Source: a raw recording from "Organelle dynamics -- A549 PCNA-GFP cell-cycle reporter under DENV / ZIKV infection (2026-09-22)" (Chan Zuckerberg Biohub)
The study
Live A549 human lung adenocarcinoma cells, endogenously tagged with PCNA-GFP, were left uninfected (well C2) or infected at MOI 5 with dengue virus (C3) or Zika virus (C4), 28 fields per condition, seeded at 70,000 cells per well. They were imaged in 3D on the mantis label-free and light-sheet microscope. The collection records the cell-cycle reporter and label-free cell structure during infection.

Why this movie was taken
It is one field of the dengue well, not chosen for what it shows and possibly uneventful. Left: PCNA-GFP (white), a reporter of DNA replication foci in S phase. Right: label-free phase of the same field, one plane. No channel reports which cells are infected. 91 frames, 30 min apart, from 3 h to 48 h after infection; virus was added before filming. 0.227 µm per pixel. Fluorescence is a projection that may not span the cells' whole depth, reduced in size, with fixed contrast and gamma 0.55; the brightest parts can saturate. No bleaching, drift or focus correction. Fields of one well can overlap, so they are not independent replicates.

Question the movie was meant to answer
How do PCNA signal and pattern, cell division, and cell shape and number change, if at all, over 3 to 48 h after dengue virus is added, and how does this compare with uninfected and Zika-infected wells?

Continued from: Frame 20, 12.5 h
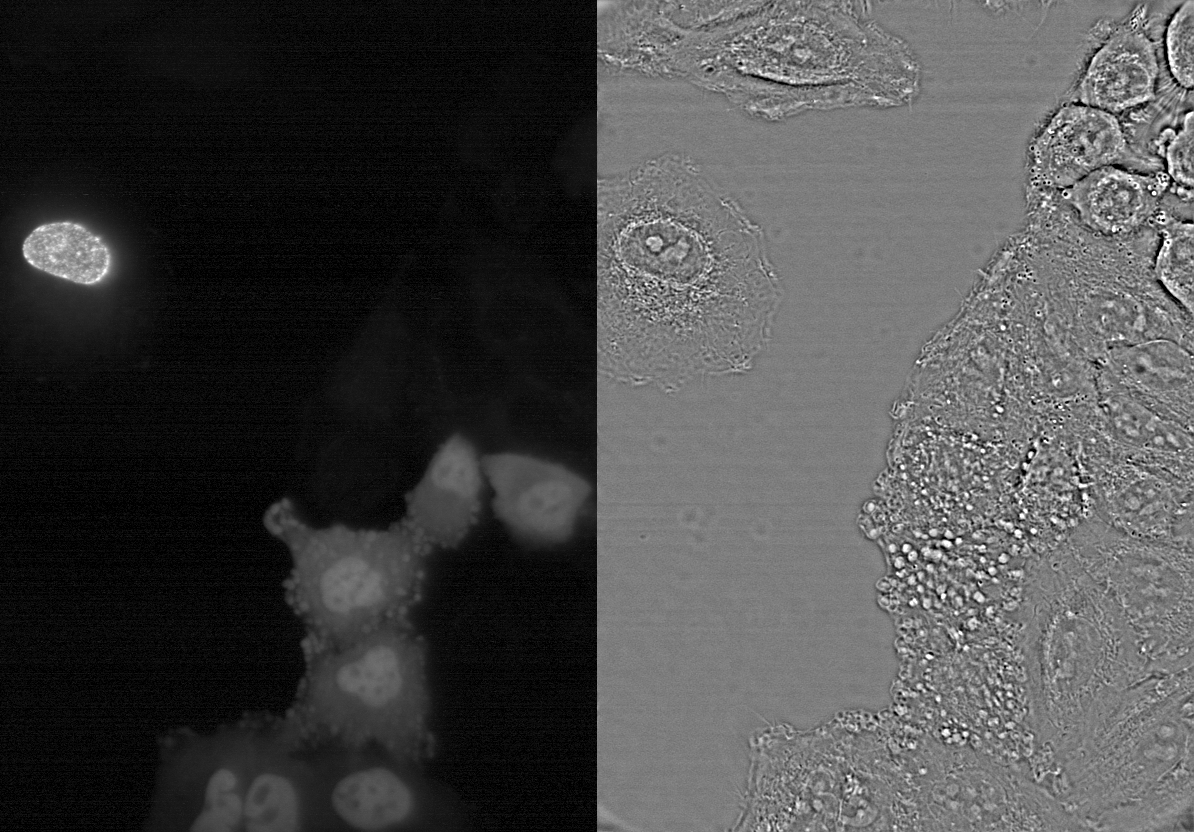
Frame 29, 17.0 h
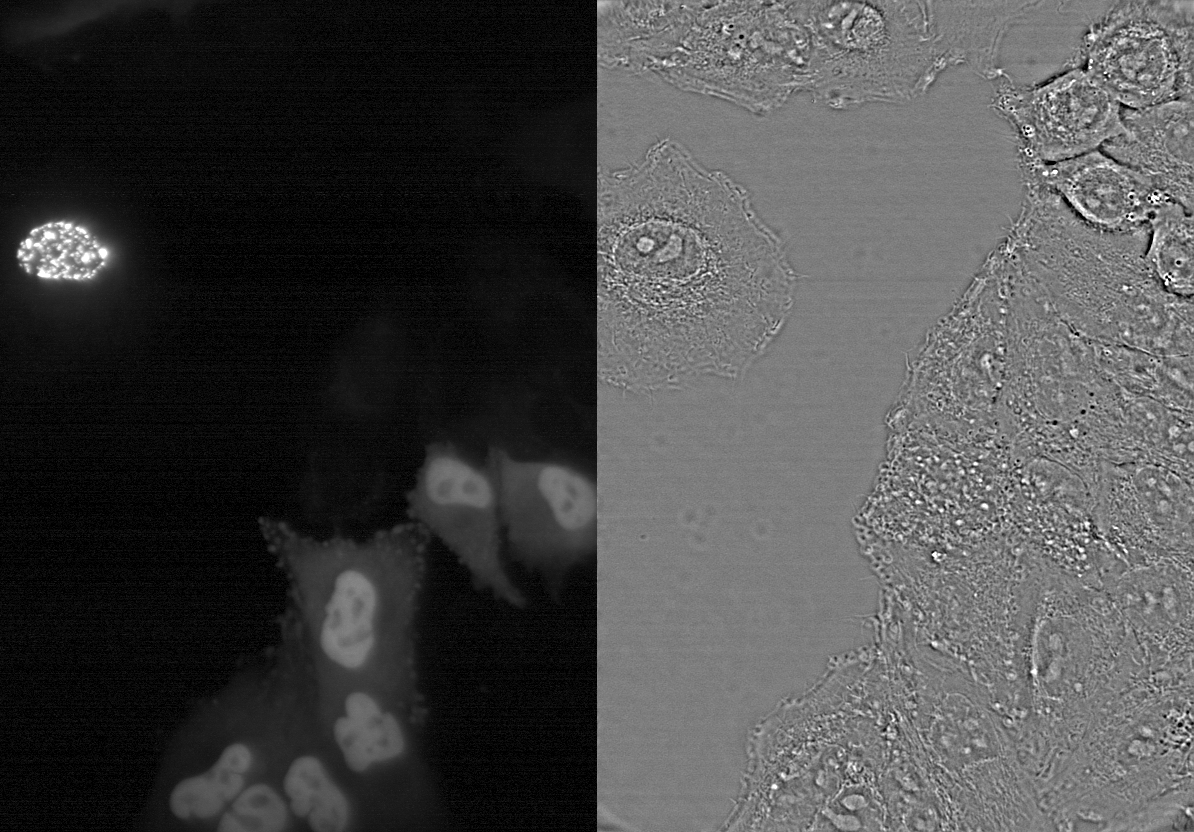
The tagged daughters are settling into G1 while the isolated cell nears the end of S phase. That cell's fine PCNA mesh coarsens gradually from about 13 h and sits in bright, well-separated foci by 17 h, as expected when clamps gather on late-replicating, probably heterochromatic, domains. Its nucleus has been grainy since filming began at 3 h, so it has probably been replicating for about 14 h; it is progressing, not stalled.

In the middle cell's daughters, blebbing subsides and even PCNA strengthens in the nucleus relative to the cytoplasm as import continues. The upper nucleus lengthens around a dark cleft, while the lower becomes deeply lobed, perhaps after uneven envelope reassembly. One daughter of the lobed-nucleus cell extends a tail from 15 h, regaining polarity. No tagged daughter shows S-phase foci, even the lowest pair 8.5 h after division.

A PCNA-dim cell beyond the gap also divides: it is round by 13 h, a rounded pair at 13.5 h, blebbing at 14 h and flattened by 17 h. Dengue is not visibly blocking division here.

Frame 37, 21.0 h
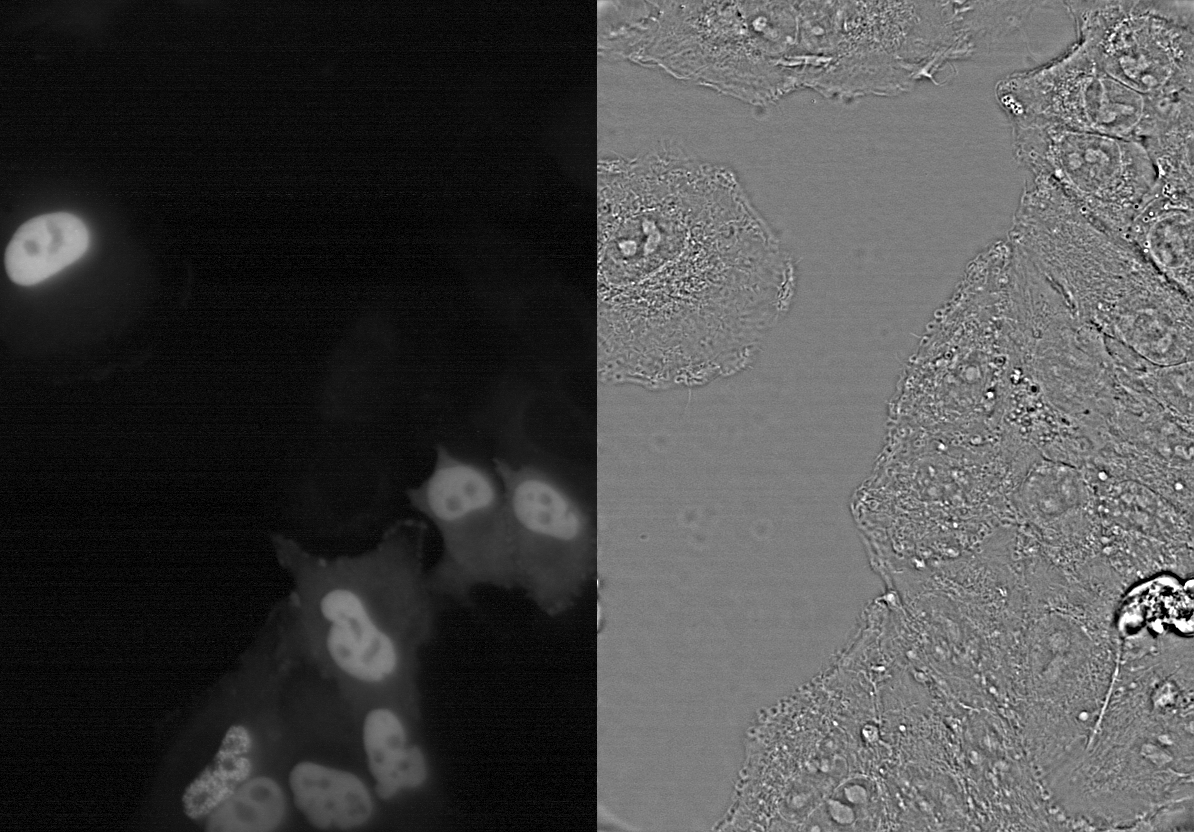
The cell cycle keeps turning over: one tagged cell finishes replicating as a newborn one starts. The isolated cell still has coarse late-S foci at 18 h but bright, even PCNA around its nucleoli by 18.5 h, bar a few faint specks. If its grain at 3 h was already early S phase, replication took at least 15 h. It stays flat with an intact nucleus, having spent at least 2.5 h in G2, about as long as the sheet cells did.

Among the nuclei at the place of the lowest cell's daughters, the curved one gathers PCNA into foci by 19 h, and they fill it through 21 h. This looks like S-phase entry roughly 10.5 h after division. Its touching neighbour stays even, which weakens the binucleate idea, since nuclei sharing cytoplasm usually replicate together. The other daughters remain in G1, and the middle cell's lower nucleus loses some lobing.

A compact, granular, PCNA-negative cell appears over the sheet at 18 h and is already displaced by 18.5 h, trailing a thin strand by 20.5 h. Such quick movement suggests a dying or loosely attached cell that drifted in, but its origin and any dengue link are unknown.

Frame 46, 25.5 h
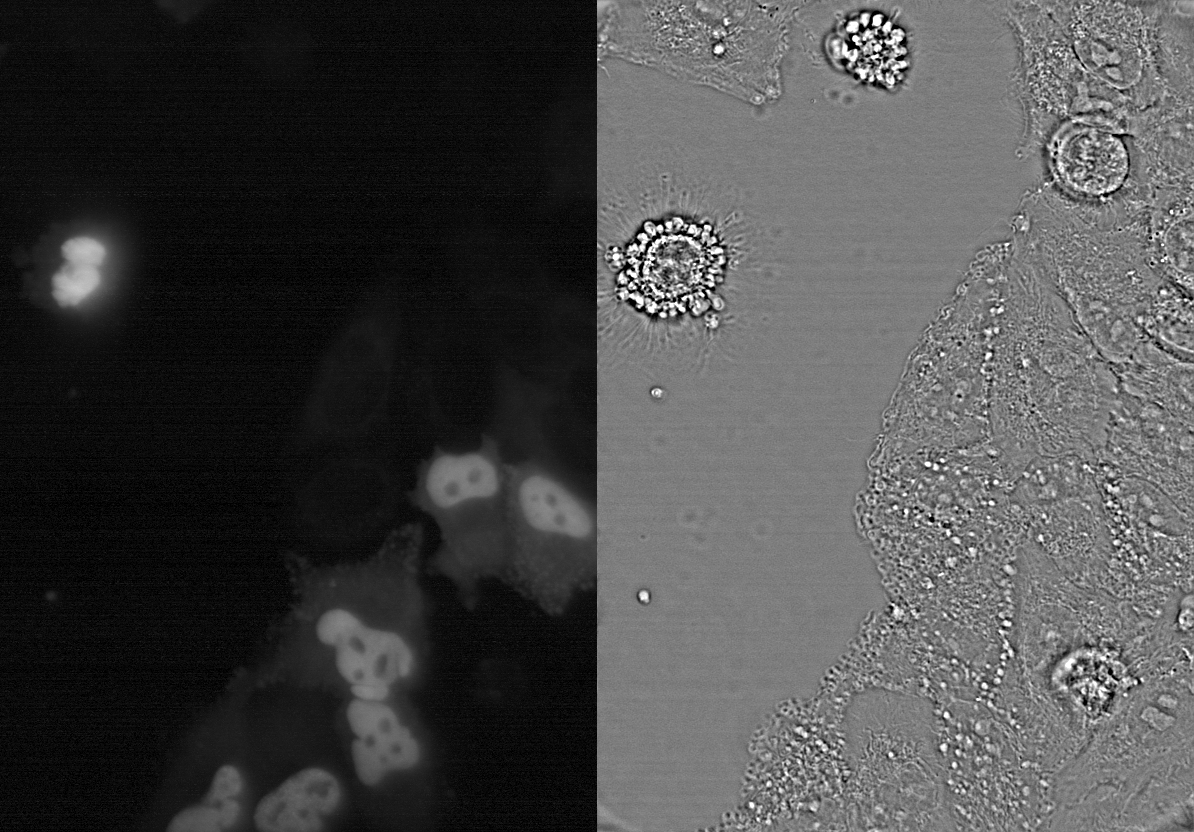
Cell death now appears beside continued cycling. The isolated cell holds even, nuclear PCNA and stays flat through 25 h, at least 6.5 h after S phase and well beyond the sheet cells' 1 to 3 h G2. By 25.5 h it is round, ringed with blebs and retraction fibres, and its PCNA sits in two compact lumps. Mitotic cells here dispersed PCNA, so this is probably apoptosis with nuclear collapse, though aberrant mitosis is possible. Among the PCNA-dim cells beyond the gap, a similar blebbing ball stands from 24.5 h as the adjoining margin retracts. The timing suits dengue-induced death, but light damage or background loss could also explain it.

PCNA-dim sheet cells still enter mitosis: one rounds smoothly at 23 h and is re-spreading by 23.5 h, and another at 25.5 h shows a central band that is probably aligned chromosomes. The curved nucleus loses its foci by about 22.5 h, only some 3 h after they appeared and without a coarse late stage, so this replication episode was unusually short or incomplete. A broader neighbour has foci from 22 h that soften after 24 h but persist to 25.5 h, fitting ongoing S phase. The middle cell's upper daughter nucleus becomes more lobed, and refractile granules accumulate across the sheet, perhaps lipid droplets or vacuoles from stress.

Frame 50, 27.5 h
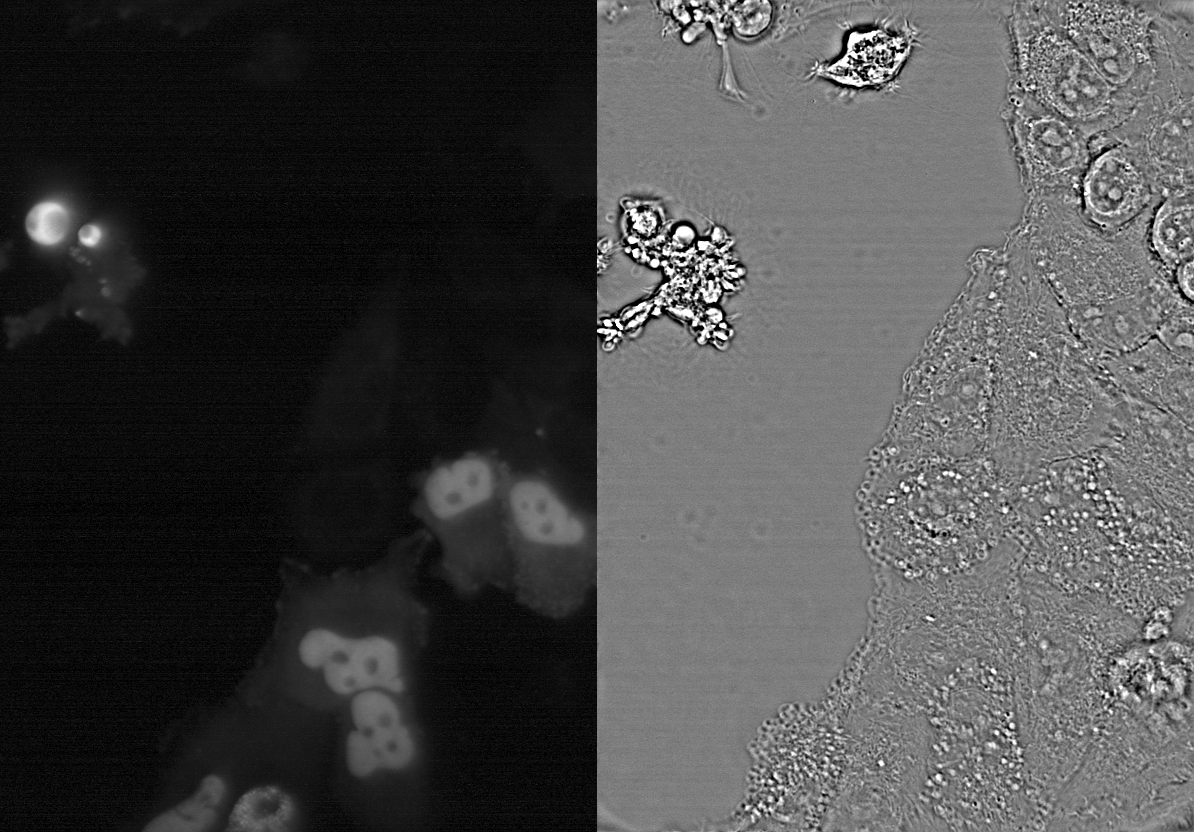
The isolated cell has died by apoptosis, which settles the doubt about aberrant mitosis. From 26 h its blebbing body breaks into lobes, and PCNA sits in one large round body plus smaller spheres and specks. By 27 h these have dark pockets, as expected when the nucleus fragments and its contents separate from condensed chromatin. A flat PCNA-dim cell beyond the gap collapses into blebs and a retraction strand between 27 and 27.5 h. Its neighbour, the blebbing ball, becomes angular and spiky, so it is either shrivelling or partly re-adhering.

Division continues nearby: the smoothly rounded sheet cell splits by 26 h and one daughter has flattened by 27 h, while another round cell probably divides by 27 h. Sheet cells gather granules around their nuclei. The broad tagged nucleus has kept granular PCNA since 22 h and shows crisp foci again at 27.5 h, so it is still in S phase, but four others stay even, 15 to 17 h after division, probably in long G1. Death by dengue remains plausible, but nothing here shows that the dying cells are infected.

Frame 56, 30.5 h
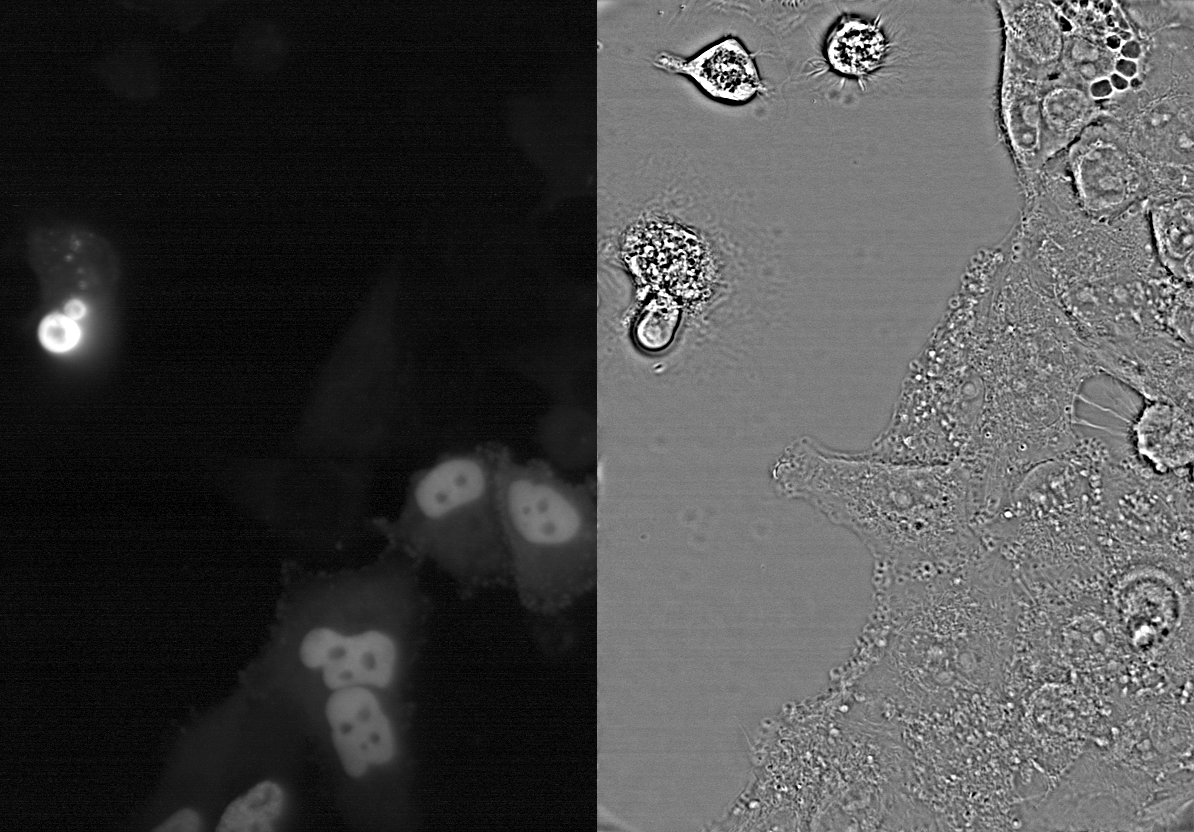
Division and death continue side by side. Within the sheet, one upper PCNA-dim cell is round at 28.5 h with a central band of probably aligned chromosomes, and two rounded daughters replace it at 29 h. Farther in, a flat cell contracts at 29.5 h, is two smooth bodies at 30 h, and by 30.5 h two flat nuclei lie where one had been, so it probably divides too. Beside the dividing upper cell, a neighbour fills with large clear vacuoles from 29 h, possibly swollen endosomes or dilated ER; infection could cause this, but so could other stress. A margin cell stays motile, pushing a broad protrusion into free space from 29.5 h, and another cell contracts on retraction fibres at 30.5 h.

The apoptotic isolated cell consolidates rather than scatters. Its lobes draw together into one granular mass by 29 h, then a smooth lobe carrying the main PCNA body bulges out by 30.5 h. PCNA forms a shell around a dark core, probably excluded by condensed chromatin. This late movement suggests residual actomyosin contraction. The two detached PCNA-dim cells remain compact.

The broad nucleus keeps PCNA foci, still clear at 29.5 h and finer by 30.5 h, so it has been in S phase for at least 8.5 h without reaching coarse late foci. Four other tagged nuclei stay even, 18 to 20 h after division, an increasingly long G1.

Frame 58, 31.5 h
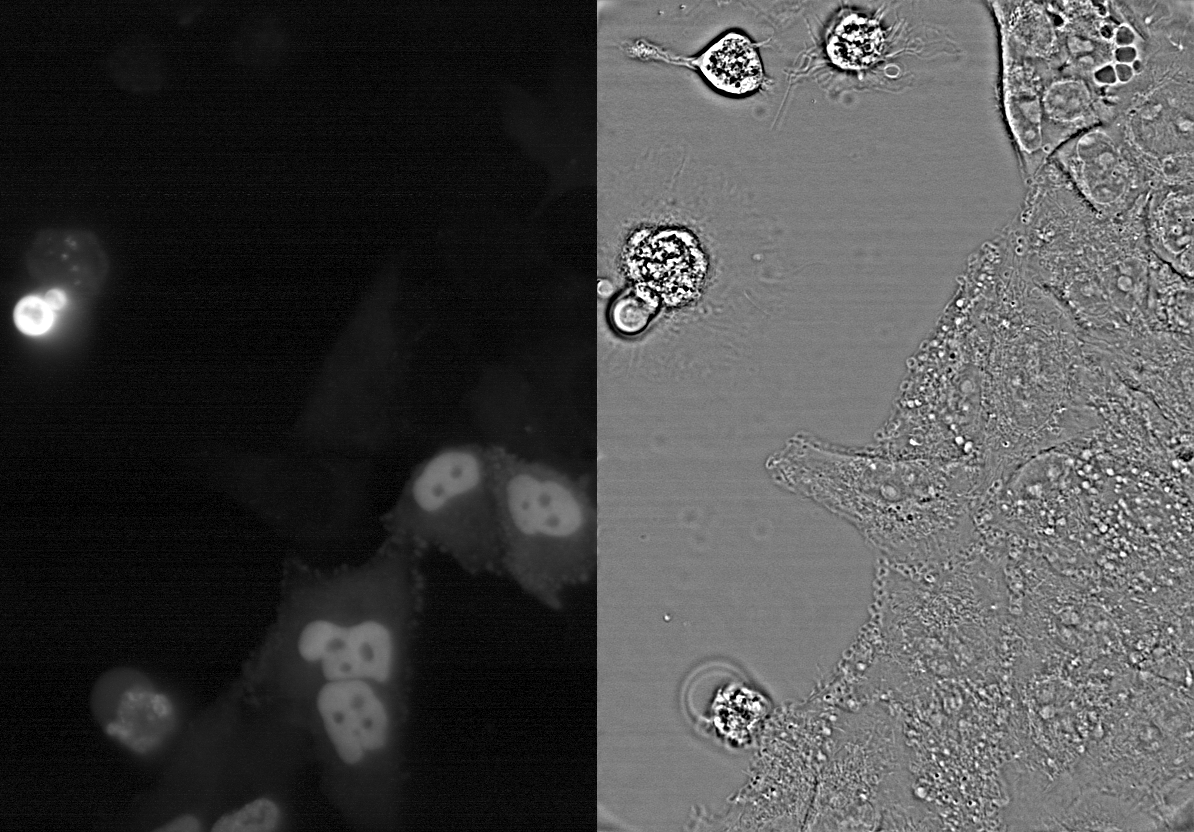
Another dying, PCNA-positive cell arrives at the lower sheet margin, where nothing stood at 31 h. All the intact tagged sheet nuclei are still present, so it probably floated in rather than died there. Its body is shrunken and granular, with clumped fluorescence. The thin balloon beside it holds faint, even signal, as expected if the plasma membrane has lifted off its cortex and filled with soluble protein. This suggests late apoptosis moving toward secondary necrosis, but its history and infection status are unknown.

The apoptotic isolated cell rounds up further, and its smooth lobe shifts around the granular mass. Its bright PCNA shell persists, so it has not lost all its contents. The two detached dim cells stay compact, with longer strands.

The contracted sheet cell and its retraction fibres are gone by 31 h, replaced by flat, granule-rich cytoplasm, so it probably re-spread. Four tagged nuclei remain even, 19 to 21 h after division, still without evident S-phase entry.

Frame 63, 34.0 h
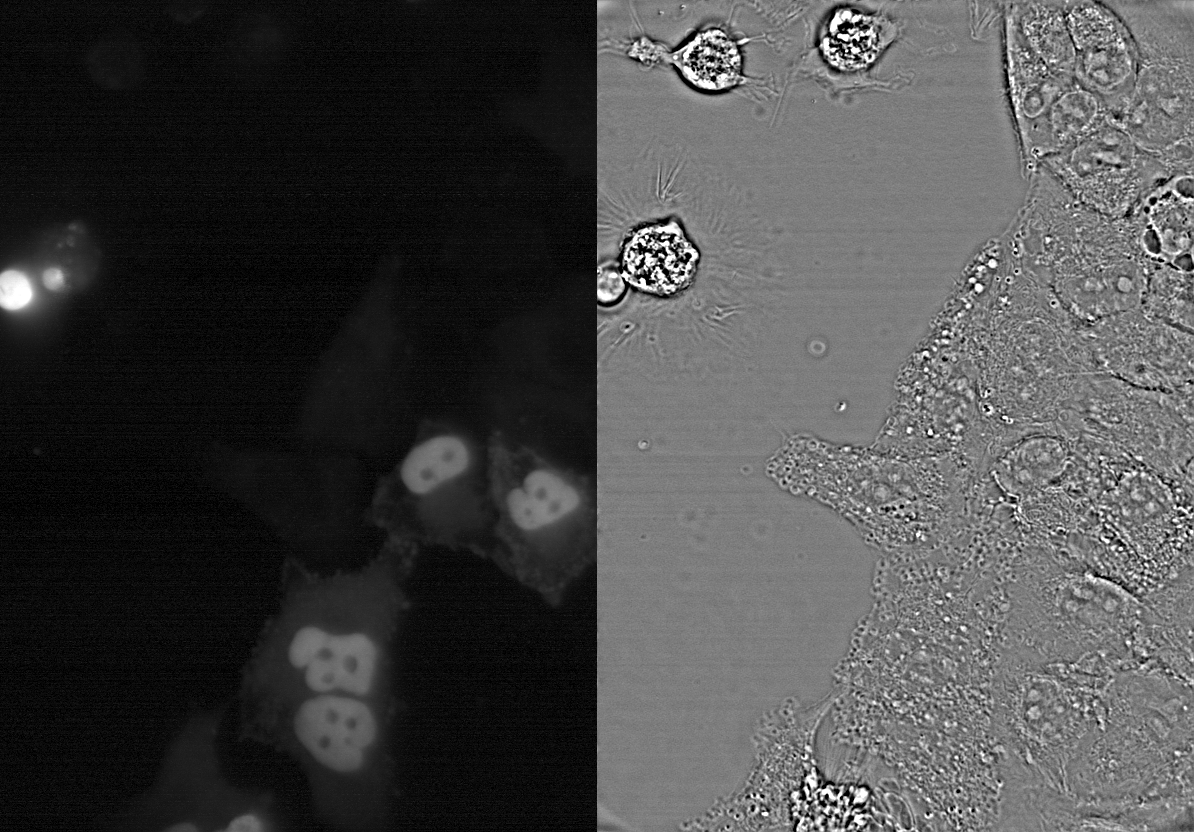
Death now reaches the sheet itself, and takes a cell that was replicating. At 34 h the cell around one of the lowest tagged nuclei abruptly contracts into a coarse, granular mass, opening a gap crossed by strands to its neighbour. Its flat nucleus still held granular S-phase PCNA at 33.5 h, about 11.5 h after its foci appeared, and is smaller and about half again as bright at 34 h. Contraction in place with nuclear condensation fits early apoptosis better than a drifting corpse landing, though the frame edge hides part of it.

The ballooned dying cell is gone by 32 h, supporting the view that it was unattached. In the isolated apoptotic cell, the PCNA shell fills in and a smaller body separates from it by 33 h, suggesting further fragmentation; retraction fibres still radiate from the granular mass.

The large vacuoles in the upper cell disappear by 33.5 h beside well-defined nuclei, so they may be reversible rather than a step to death, unless they left the focal plane; a neighbouring cell carries similar ones at 33.5 h. Four tagged nuclei still show no foci 22 to 23.5 h after division; the upper pair's cells thicken and one nucleus compacts, suggesting contraction. A dengue cause remains unproven.

